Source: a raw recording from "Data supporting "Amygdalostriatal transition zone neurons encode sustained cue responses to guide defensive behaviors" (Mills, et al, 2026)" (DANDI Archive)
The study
The authors image calcium in Drd1a- or Drd2-expressing neurons of the amygdalostriatal transition zone (ASt), between the amygdala and the tail of the striatum, in freely moving mice. They ask how these neurons represent threat and reward cues and how this relates to defensive behaviour.

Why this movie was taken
It is one of many trials, collected to compare reward and shock tones, trained and unpaired control mice, and cell types. Here a male Drd2-Cre mouse (J650), trained on both tones, gets one shock-predicting tone (imaged trial 8 of 30). One-photon head-mounted Miniscope; unnamed calcium indicator, brighter when a neuron is active. Left: fluorescence, mostly out-of-focus glow. Right: change from each pixel's baseline (30th percentile of this clip), smoothed over space and 3 frames, diffuse background subtracted; active cells appear bright, and paired light and dark edges are residual motion. The clip runs 0 to 21.07 s in 159 frames (about 0.13 s each, 2 raw frames averaged). Tone starts at 8.8 s, nominally for 10 s; shock delivery is not logged; no reward-port entry detected. Motion-corrected by the authors; bleaching uncorrected; scale not recorded.

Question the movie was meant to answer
Does activity of Drd2-expressing ASt neurons change around the shock-predicting tone, in which cells, when and for how long?

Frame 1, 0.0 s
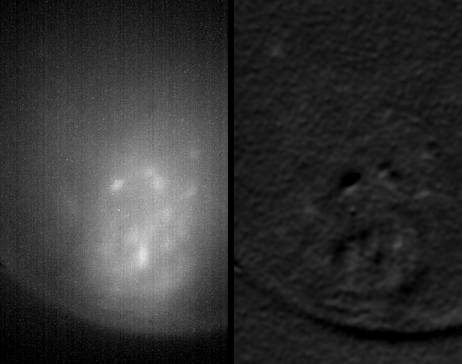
Drd2-expressing neurons of the amygdalostriatal transition zone are being imaged before the tone. Most are probably striatal-type GABAergic projection neurons. In other striatal regions, such cells fire sparsely until convergent excitation depolarises them, and D2 receptors, coupled to Gi, let dopamine dampen their excitability. The ASt sits where sensory and amygdala inputs can meet, so it could turn a learned cue into a defensive response. Spikes open voltage-gated calcium channels and calcium binds the indicator, so each cell's brightness is a slow, indirect trace of its firing that outlasts the spikes. This mouse knows both a reward and a shock tone, and the shock tone comes at 8.8 s, so these first seconds give the pre-cue reference.

The population looks largely quiet now. A handful of cell-like bodies stand out from the out-of-focus glow, which shows resting indicator and calcium rather than current firing, and the baseline-subtracted view has no strong cell-shaped rise, only faint patches. One resting-bright cell instead shows a deep dark patch with a light lower rim. Tissue displacement probably explains much of this, as the lens-edge band is also dark, although calcium below that cell's later baseline cannot be excluded.

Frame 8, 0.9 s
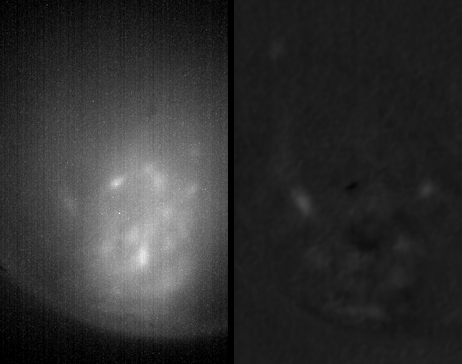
One Drd2-expressing neuron probably becomes active here, almost eight seconds before the tone, so this is ongoing activity rather than a cue response. An elongated cell at the flank of the resting-bright group begins to brighten in the first frames, is clear by 0.5 s, peaks at about 0.7–0.8 s and stays up through 0.9 s, when it also shows faintly in the raw fluorescence. Calcium entry during a few spikes or a short burst would explain a rise this fast, and slow calcium clearance and indicator unbinding would hold it up. While it is brightest, a faint streak runs outward beyond the cell, perhaps one of its processes.

A smaller cell on the opposite flank is already modestly raised when the clip starts and changes little, so any burst that loaded it with calcium came earlier; it looks more compact from about 0.5 s mainly because the tissue settles. The elongated cell has no matching dark edge and persists as the lens-edge band fades, so sideways motion is unlikely there. The resting-bright cell's dark patch shrinks with that band, supporting displacement over a real calcium dip.

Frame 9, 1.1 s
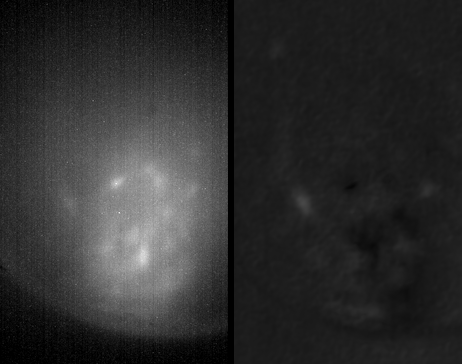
The elongated Drd2-expressing cell keeps about four fifths of its peak signal at 1.1 s, so its calcium remains raised, either from continued spiking or from slow clearance after the burst. The tone is still more than seven seconds away.

The smaller cell on the opposite flank dims in a single step, but this is weak evidence that its calcium is falling. Its whole side of the field loses roughly 4–8% of its light in the same step, including the brightest lower cell, the glow between cells and areas with no cell bodies, while the far side loses only 2–3%. Such a one-sided, nearly simultaneous drop crosses cell outlines, so a brief optical change, such as a tilt of the microscope on the head, is more likely than several neurons falling silent together or neuropil calcium dropping. The upper resting-bright cell keeps its dark patch, so its cause remains unresolved.

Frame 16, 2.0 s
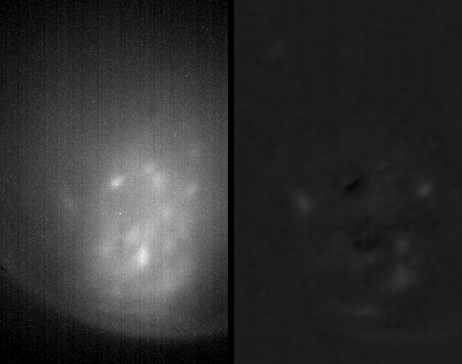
The active Drd2-expressing neurons are slowly winding down, still almost seven seconds before the tone. The elongated flank cell fades steadily and by 2.0 s keeps about half of its peak. Its firing has probably slowed or stopped, with pumps and exchangers clearing calcium over about a second. The smaller opposite cell returns to nearly its earlier brightness as the one-sided dimming lifts, so it probably kept its calcium throughout and need not have fired again.

Below it, a compact signal that was already faintly visible in the first second reappears from about 1.7 s, which fits a real cell unmasked rather than a new event. A more diffuse signal beneath it is newer: from about 1.9 s it rises above its earlier level, so some calcium entry in a deeper cell or in neuropil is possible. The rapid lifting of the broad dark region supports an optical cause over shared silencing. The upper resting-bright cell's dark patch persists.

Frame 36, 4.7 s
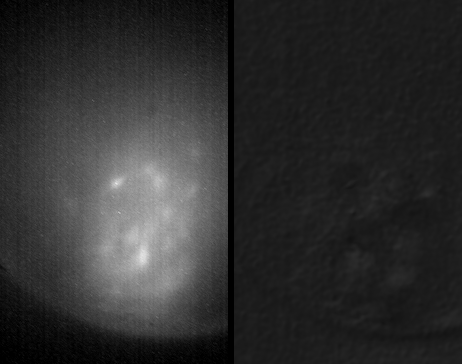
The active Drd2-expressing neurons return toward rest, with about four seconds left before the tone. The elongated flank cell still keeps about a quarter of its peak at 3.7 s and is close to rest by 4.7 s, while the smaller opposite cell declines gradually to a faint trace at 4.7 s. Calcium extrusion and indicator unbinding without much new firing would give these decays; their slowness could also reflect a few extra spikes. Of the two weaker signals, the compact one fades steadily, while the diffuse one lingers longer, more like deeper cells or neuropil than one sharp burst.

The upper resting-bright cell's dark patch nearly vanishes at 2.4 s, returns by 2.9 s and is almost gone again at 4.7 s. Such reversals favour displacement over a sustained calcium dip. Slight motion also softens 4.7 s, so the faintest signals there are uncertain. The pre-tone reference therefore includes sparse, slowly decaying activity that largely subsides.

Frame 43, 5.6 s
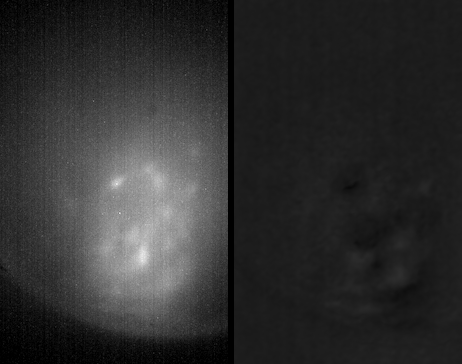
The Drd2-expressing neurons show at most a weak, brief rise about three seconds before the tone. The two faint signals below the smaller flank cell strengthen again from about 5.1 s, peak near 5.3–5.5 s and are already weaker at 5.6 s; the smaller flank cell itself stays at its faint level until it dips at the end. A few spikes could do this, perhaps through shared input linked to the mouse's own movement.

Displacement is at least as likely, because the two rise and fall together and do so as the tissue shifts and sharpens slightly. Meanwhile the upper resting-bright cell's dark patch returns, and the brightest lower cell darkens along its lower side too, as a common tissue shift would produce, while the centre of the group falls below baseline. The compact signal's return in the same place does suggest a real cell rather than noise, but not that it fired. The elongated flank cell stays at rest, so its earlier burst has not recurred.

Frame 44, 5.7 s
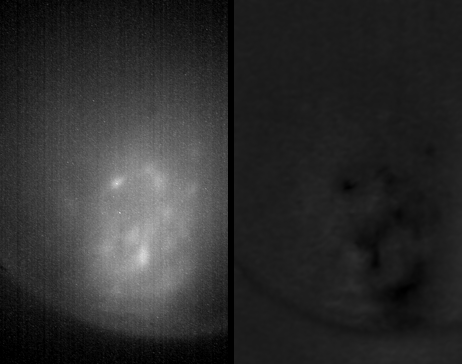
The Drd2-expressing neurons dim here for a reason that is probably optical, so this interval says little about their firing. Within about 0.13 s several resting-bright cells and the glow between them drop below baseline together. The loss is one-sided: by 5.7 s the cells' side of the field has lost up to about 13% of its light, including areas well away from any cell body, while the opposite flank has lost only 2–3%. Extrusion and indicator unbinding would normally take longer, and falling calcium in a few neurons would not dim featureless glow far from them, so a brief tilt of the microscope or a partly blocked light path is the better explanation. Coordinated inhibition is not needed, although a small real dip hidden beneath the dimming cannot be excluded.

The smaller flank cell and the two faint signals below it all but vanish in the same step. That is too abrupt for ordinary calcium decay, so the shared dimming has probably masked them. No new cell-shaped rise appears, with about three seconds left before the tone.

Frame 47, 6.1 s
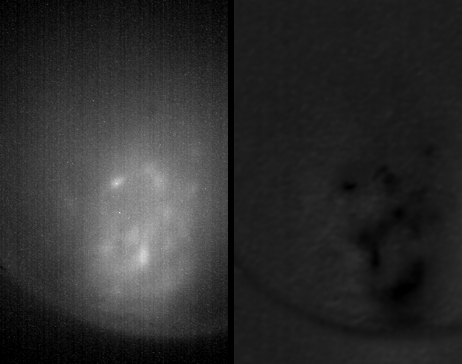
The Drd2-expressing neurons show no new activity here. The shared fall in fluorescence deepens at 5.8–6.0 s, then partly lifts by 6.1 s. At its deepest it reaches about 20% over the lower outer flank of the glow, where no distinct cell bodies stand out, and also covers the upper resting-bright cell, the arc of cells beside it and the group's centre, while the opposite flank loses only a few per cent. So the dip was not complete at 5.7 s.

A brief tilt or shading of one side of the field remains the best explanation: the resting cells barely move sideways and lose contrast only about as much as they lose light, as expected from less light rather than from blur. The quick partial recovery fits this too, since renewed calcium entry would need many neurons to fire again at once. A real fall in neuropil calcium could still contribute on the flank. The smaller flank cell and the two faint signals below it do not return as the dimming eases, so nothing suggests new firing in them, nearly three seconds before the tone.

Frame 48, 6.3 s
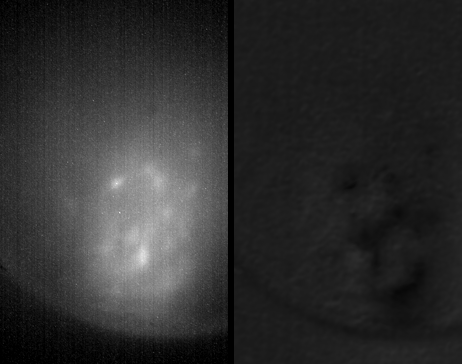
The Drd2-expressing neurons return toward their pre-tone resting fluorescence as the shared dimming lifts, with no sign that they fire to get there. Within about 0.2 s the arc of cells beside the upper resting-bright cell recovers most of its loss. The lower outer flank shrinks to a narrow dark rim, and the lens-edge band fades in step. Light returns together to cells and to featureless glow on the affected side, which fits the end of an optical disturbance better than synchronous calcium entry. It also makes a real fall in neuropil calcium on the flank less likely as the main cause there.

The group's centre stays modestly below baseline and the upper cell keeps a small dark patch, so the tissue has probably not fully resettled. A faint, diffuse lightening beside the brightest lower cell is too weak and poorly bounded to count as a transient. The flank neurons remain quiet about 2.5 s before the tone.

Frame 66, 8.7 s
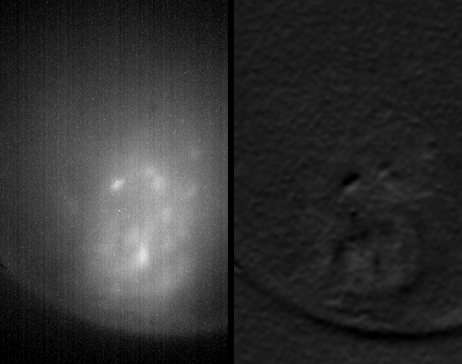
The Drd2-expressing neurons reach the last moment before the tone without a clear new transient. The shared dimming is mostly gone by 6.7 s, completing the recovery from the one-sided disturbance, and the flank neurons that were raised in the first seconds stay quiet.

A broad, soft rise flanks the brightest lower cell from 6.7 s and remains through 8.7 s. The lightening dismissed at 6.3 s is therefore persistent, but it has no cell outline. It could be modest calcium in neuropil or deeper cells, or simply changed focus.

From about 7.5 s displacement returns, peaks near 8.3 s and eases slightly by 8.7 s. The upper resting-bright cell and cells of the arc gain paired dark and light edges while the lens edge darkens, so the tissue has probably shifted, perhaps as the mouse moved its head. Because this precedes the tone, the same edges persisting afterwards would not be evidence of a cue response.

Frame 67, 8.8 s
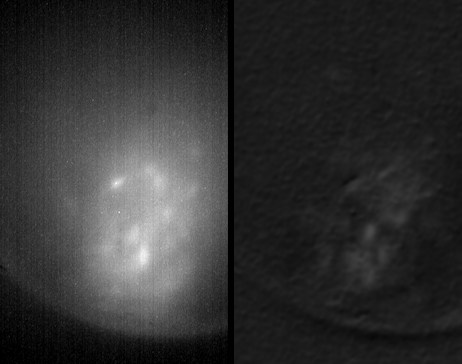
At about tone onset the Drd2-expressing neurons brighten as a group. The clearest is a neuron just above the brightest lower cell: a compact rise appears there within one frame, and the same cell body stands out in the raw fluorescence, where it was barely distinct at 8.7 s. The neuron at the end of the arc, the upper resting-bright cell, the tissue around the brightest lower cell and the out-of-focus glow across the group all lift in the same frame, the glow by about 5%.

Sound-driven input exciting many cells and their neuropil at once could do this; in the neighbouring tail of the striatum, neurons respond to sound in about 15 ms, with no difference between D1 and other cells (PMC9532017). The displacement also eases in this step and sharpens the upper cell, removing most of its dark patch. It is a poor explanation for the glow, however: a similar settling in the first second left the glow almost unchanged. With onset falling within a frame of the tone, a cue response is possible but unproven; persistence while the tissue stays still would support it.

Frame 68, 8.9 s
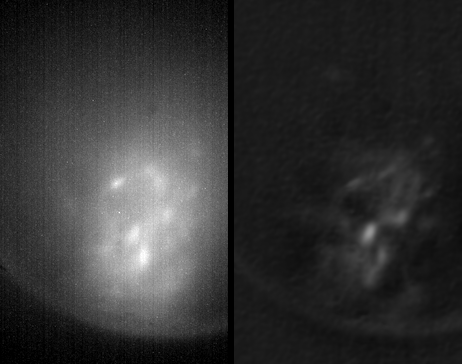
Drd2-expressing neurons are now probably firing together, within about 0.1 s of tone onset. The neuron above the brightest lower cell brightens sharply, and a second, at the end of the arc facing it, goes from a vague lift to a compact rise. Both match cell bodies that stand out in the raw fluorescence. The out-of-focus glow across the group climbs too, to about 10% above its level just before the tone, which suggests that deeper cells and neuropil share the excitation. Shared sound-driven input, with each spike opening calcium channels, would explain this near-simultaneous rise.

The tissue is still settling: the upper resting-bright cell loses its dark patch and the lens-edge band nearly disappears. Refocusing could therefore sharpen these cells, and most of the upper cell's gain so far could be this, but the first neuron's gain far exceeds it, favouring real calcium entry. The rise around the brightest lower cell narrows to its flank and the area below, so a neighbouring neuron or a slight shift of the bright cell could cause it. The three-frame smoothing blurs exact onset, so a cue response is likelier but still unproven.

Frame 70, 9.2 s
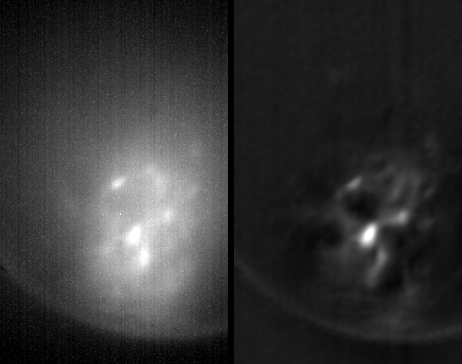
One Drd2-expressing neuron now clearly dominates the group and is probably firing repeatedly. The cell above the brightest lower cell climbs at each step through 9.2 s, about 0.4 s after tone onset, and in the raw fluorescence it now rivals or exceeds that resting-bright neighbour. A single spike's calcium would usually be levelling off by then, so continued calcium entry during a burst is more likely, although slow indicator kinetics could prolong the rise. Its growth in place, without a matching dark edge, makes refocusing an inadequate explanation and strengthens the case for a cue response, though one trial cannot exclude movement-related firing.

It is not alone. The neuron at the end of the arc roughly doubles its rise, and the upper resting-bright cell climbs well above its settled pre-tone level, more than the small remaining displacement would explain, so it too is probably admitting calcium. The out-of-focus glow peaks about 14% above its pre-tone level, consistent with many deeper cells or neuropil joining in. The dark centre of the group is not inhibition: it brightens in the raw fluorescence, and only looks dark because the background around bright cells is subtracted.

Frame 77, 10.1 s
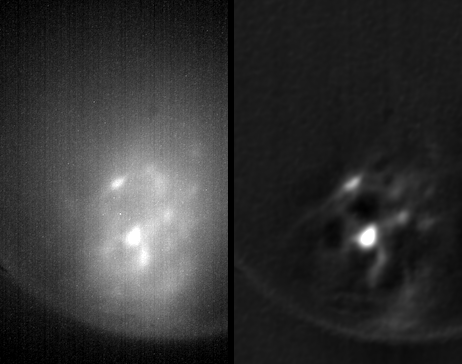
The dominant Drd2-expressing neuron keeps its calcium high more than a second after tone onset, which fits continued spiking better than one brief burst. Its saturated soma grows until about 9.9 s and has just begun to shrink by 10.1 s; the display clips its peak. Slow indicator unbinding could also help hold it up. The neuron at the end of the arc instead loses about a third of its rise and the out-of-focus glow starts to sink, so the group's early drive was probably brief, and the cells share an onset but not a duration.

The upper resting-bright cell follows a stepped course: it climbs until about 9.5 s, levels off, then starts a second rise by 10.1 s, with a faint streak extending outward from it. The lens-edge band barely changes meanwhile, so added calcium entry is more likely than displacement. Overhead tracking puts the mouse's fastest movement of the clip at about 9.5–10.5 s, roughly five times its speed in the second before. The first rise therefore precedes most of that dash, whereas the second falls within it and could be movement-related. The strip beside the brightest lower cell barely changes.

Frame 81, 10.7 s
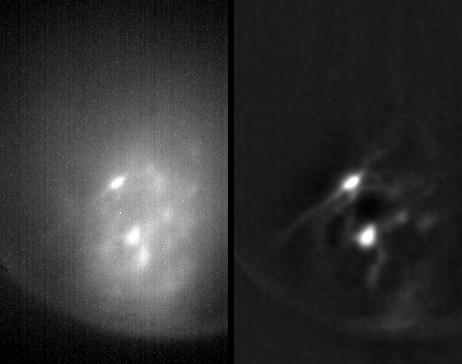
A second Drd2-expressing neuron, the upper resting-bright cell, now completes a second and larger rise, nearly two seconds after tone onset. Its soma brightens at almost every step from 10.0 s while the lens-edge band fades, so real calcium entry explains it better than tissue movement. The earlier faint streak sharpens into a long, thin process running outward from the soma, with a shorter branch beside it and a fainter extension from the opposite pole. These are probably dendrites: in other striatal projection neurons, back-propagating spikes open dendritic calcium channels (PMC6481990). A focus change could still help reveal them.

The dominant neuron stays bright, but its saturated core has shrunk to less than half its greatest area, so firing is easing and clearance is exceeding entry. The neuron at the end of the arc, the strip and the out-of-focus glow also fade. The cells therefore peak at different times. The upper cell's second rise coincides with the mouse's dash, so movement-related drive may have boosted it; in the nearby ventral tail of the striatum many indirect-pathway neurons respond at movement onset or to footshock, and few to tones (PMC9897731). No shock is logged here, so that cause stays open.

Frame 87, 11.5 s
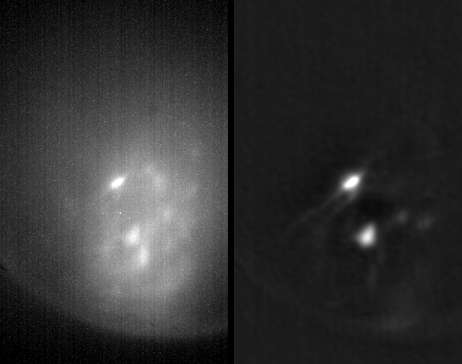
The two strongest Drd2-expressing neurons are both declining a little under three seconds into the tone, the early one further along. Its saturated core is gone by about 11.3 s, and its soma also dims in the raw fluorescence. Its spiking has probably slowed or stopped, so pumps and exchangers outpace calcium entry. Firing that adapts during the tone, or local inhibition, could cause this.

The upper cell peaks at about 10.9 s. Its soma stays saturated through 11.5 s, but the saturated area has shrunk by about two fifths, so its firing is probably easing too. Its long process fades faster, to roughly half, most plainly at its far end. Thin dendrites clear calcium quickly because they have much membrane for little volume. The strip beside the brightest lower cell nearly disappears and the lens-edge glow is almost gone, so settling tissue may contribute to the faintest losses. The neuron at the end of the arc stays weakly raised. The dash recorded by overhead tracking is over by now, so movement no longer offers an obvious drive to either cell.

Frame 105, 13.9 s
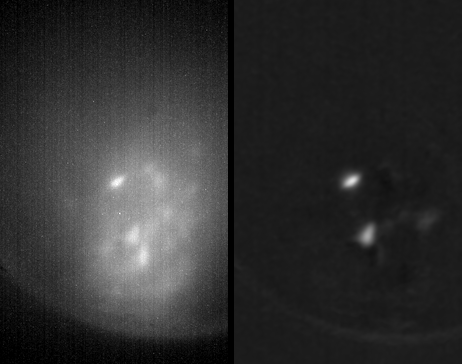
Both responding Drd2-expressing neurons are winding down while the tone should still be playing, so their activity does not simply follow the sound's duration. The upper cell's processes fade mostly by 12.3 s and are gone by 13.9 s, while its soma loses its saturated core more slowly. Dendrites clearing before the soma supports the earlier suggestion that its firing was easing, although settling tissue could also help hide thin processes.

The early cell dims most between 11.5 and about 12.3 s, then declines more slowly and stays clearly raised five seconds after tone onset. Pure clearance should keep bringing it down, so occasional spikes probably slow the fall; slow indicator unbinding is the alternative.

The out-of-focus glow across the group returns to its pre-tone level by about 12.2 s, while both somata are still bright, so the glow was not just light scattered from them: the wider population's response was probably briefer. The neuron at the end of the arc sinks almost into background, whereas a diffuse patch farther out persists, perhaps a deeper cell or neuropil. Tracking shows the mouse nearly still, as in freezing, though immobility alone does not prove it. No new cell is clearly recruited.

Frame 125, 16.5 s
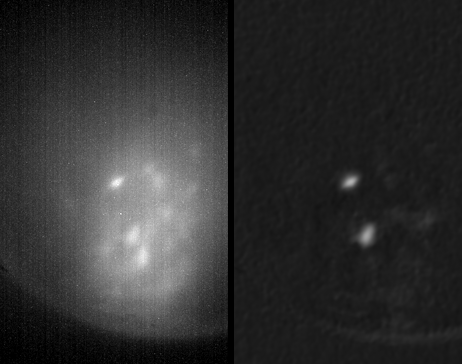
The two responding Drd2-expressing neurons take different courses here, up to nearly eight seconds after tone onset. The upper cell's soma dims gradually, so its calcium clearance exceeds entry; a fall this slow suggests firing that tapers off rather than stopping outright, though slow indicator unbinding could also stretch it. The early cell instead regains about a fifth between roughly 14.2 and 16.1 s, until it matches or slightly exceeds the upper cell, then loses that gain within about half a second. Unbinding alone cannot make a signal climb, so this supports the occasional spiking proposed at 13.9 s.

Part of the rise may not be firing. The glow over the group lifts by about 4% as the lens edge brightens to a peak near 15.3 s, so a focus or tissue change may add to it, though the upper cell shows no comparable gain. The strip beside the brightest lower cell and the dark areas in the group disappear as the edge fades, so they were probably mostly displacement. The diffuse outer patch weakens, its origin unresolved. The mouse stays nearly still, so locomotion does not explain the early cell's rise. No new neuron is clearly recruited.

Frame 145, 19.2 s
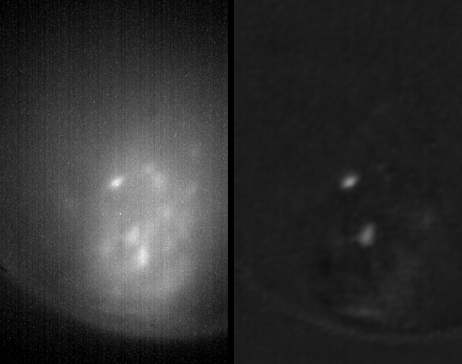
The early Drd2-expressing neuron continues its decline late in the tone, so whatever held its calcium up is weakening. Its soma dims steadily and loses almost half of its remaining signal by 19.2 s, also in the raw fluorescence. The upper cell loses only about a quarter and is again the brighter of the two. The low-level spiking proposed at 16.5 s has therefore probably become sparser or stopped in the early cell, while the upper cell's firing tapers more slowly. Slower clearance or unbinding in the upper cell is an alternative.

The tone's nominal end at 18.8 s brings no clear new rise in either cell and recruits no other neuron. That gives no evidence of an offset response within 0.4 s, and says nothing about the shock, since its delivery is unlogged. Dark patches from about 17.9 s and a light streak near the lens edge from 18.8 s fit tissue movement, which could slightly alter both somata. Both cells remain above baseline.

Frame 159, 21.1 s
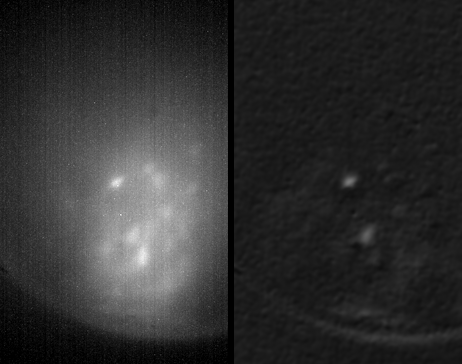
Both responding Drd2-expressing neurons keep drifting toward rest after the tone's nominal end, with no sign of a second burst. Their somata brighten slightly together near 20.0 s, the early cell by about a quarter, then dim by 21.1 s, the early cell remaining the fainter. Because the lens-edge band lightens from about 19.7 s and fine light and dark edges spread across the field, this small joint rise and fall could be mostly displacement, though a few spikes in the early cell cannot be excluded. Calcium clearance with little new spiking would explain the overall decline, and the absence of a sharp fall at tone offset suggests that the sound was not what held their calcium up this late.

No other neuron is clearly recruited. This trial therefore shows a group-wide rise at tone onset that outlasts the onset mainly in two cells: one peaking about a second after onset, and one that rises with it and then climbs again during the mouse's dash. Both are still above baseline twelve seconds after onset. Since the mouse was nearly still for most of that time, continued locomotion is unlikely to have sustained them; whether the tone, a lasting state or an unlogged shock did remains unresolved.

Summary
Drd2-expressing ASt neurons, probably mostly GABAergic projection neurons, can combine sensory and amygdala input. Their spikes admit calcium, which the indicator reports slowly and indirectly. Before the tone, activity was sparse: one flank neuron brightened to a peak at about 0.7–0.8 s, another was already raised when the clip began, and both mostly subsided by 4.7 s. A dimming at 5.7–6.3 s affected one side of the field, featureless glow included, and was probably optical.

At tone onset (8.8 s) the group brightened together. A neuron above the brightest lower cell rose most, one at the end of the arc and the upper resting-bright cell rose with it, and the out-of-focus glow climbed about 14% by 9.2 s, suggesting deeper cells or neuropil too. The glow was back by about 12.2 s. The early neuron grew until about 9.9 s, probably through repeated firing, then faded. The upper cell levelled off at 9.5–10.0 s, then rose again to a peak near 10.9 s during the mouse's fastest movement, with thin processes that were gone by 13.9 s. Both somata then declined slowly while the mouse was nearly still, apart from a small rebound of the early cell peaking near 16.0 s, and stayed above baseline at 21.1 s. Adaptation, inhibition or waning input could explain the decline during the tone.

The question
Partly answered. Activity rose at the shock-predicting tone in three distinguishable neurons and diffusely around them. The early neuron changed from 8.8 s, was strong by 9.2 s and peaked near 9.9 s. The upper cell rose clearly by 9.1–9.2 s, with a larger second step from about 10.0 s. The arc-end neuron peaked near 9.3 s and was nearly gone by 13.9 s. The two main signals declined before the tone's nominal end but lasted at least 12 s. The 8.8, 9.2, 10.7 and 21.1 s frames show this best.

One trial cannot establish that the tone caused these rises: tissue displacement preceded it, the display saturates, and shock delivery is unknown. The onset does precede most of the mouse's dash at about 9.5–10.5 s. One trial from each of two unpaired control mice showed no comparable rise at the tone, but neither did one shock-tone trial from each of two other trained mice, so the response is not universal. Threat specificity needs reward-tone trials and averages.

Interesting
1. The upper neuron lights up a long process, a shorter branch and a fainter opposite extension at 10.7 s, all fading before its soma. Back-propagating spikes, which open dendritic calcium channels in striatal projection neurons (PMC6481990), may fill dendrites with calcium that clears quickly. The processes are convincing; their dendritic identity and this mechanism are only probable, since focus may contribute. Two-photon imaging with labelled morphology could test it.

2. The two main neurons rise together, but the upper one adds a second step about a second later, as the mouse dashes. A shared sound-driven component followed by a movement-related one would fit: in the nearby ventral tail of the striatum, many indirect-pathway neurons respond to movement onset or footshock and few to tones (PMC9897731). The two steps are clear here, but their causes are a guess. Aligning repeated trials to tone onset and to movement onset would separate them.

3. The flank neurons raised before the tone show no clear tone response, so cue-responsive and spontaneously active cells may be partly separate subsets. Confidence is low from one trial with movement. Tracking the same cells across all 30 trials, including reward tones, would test whether membership is stable.

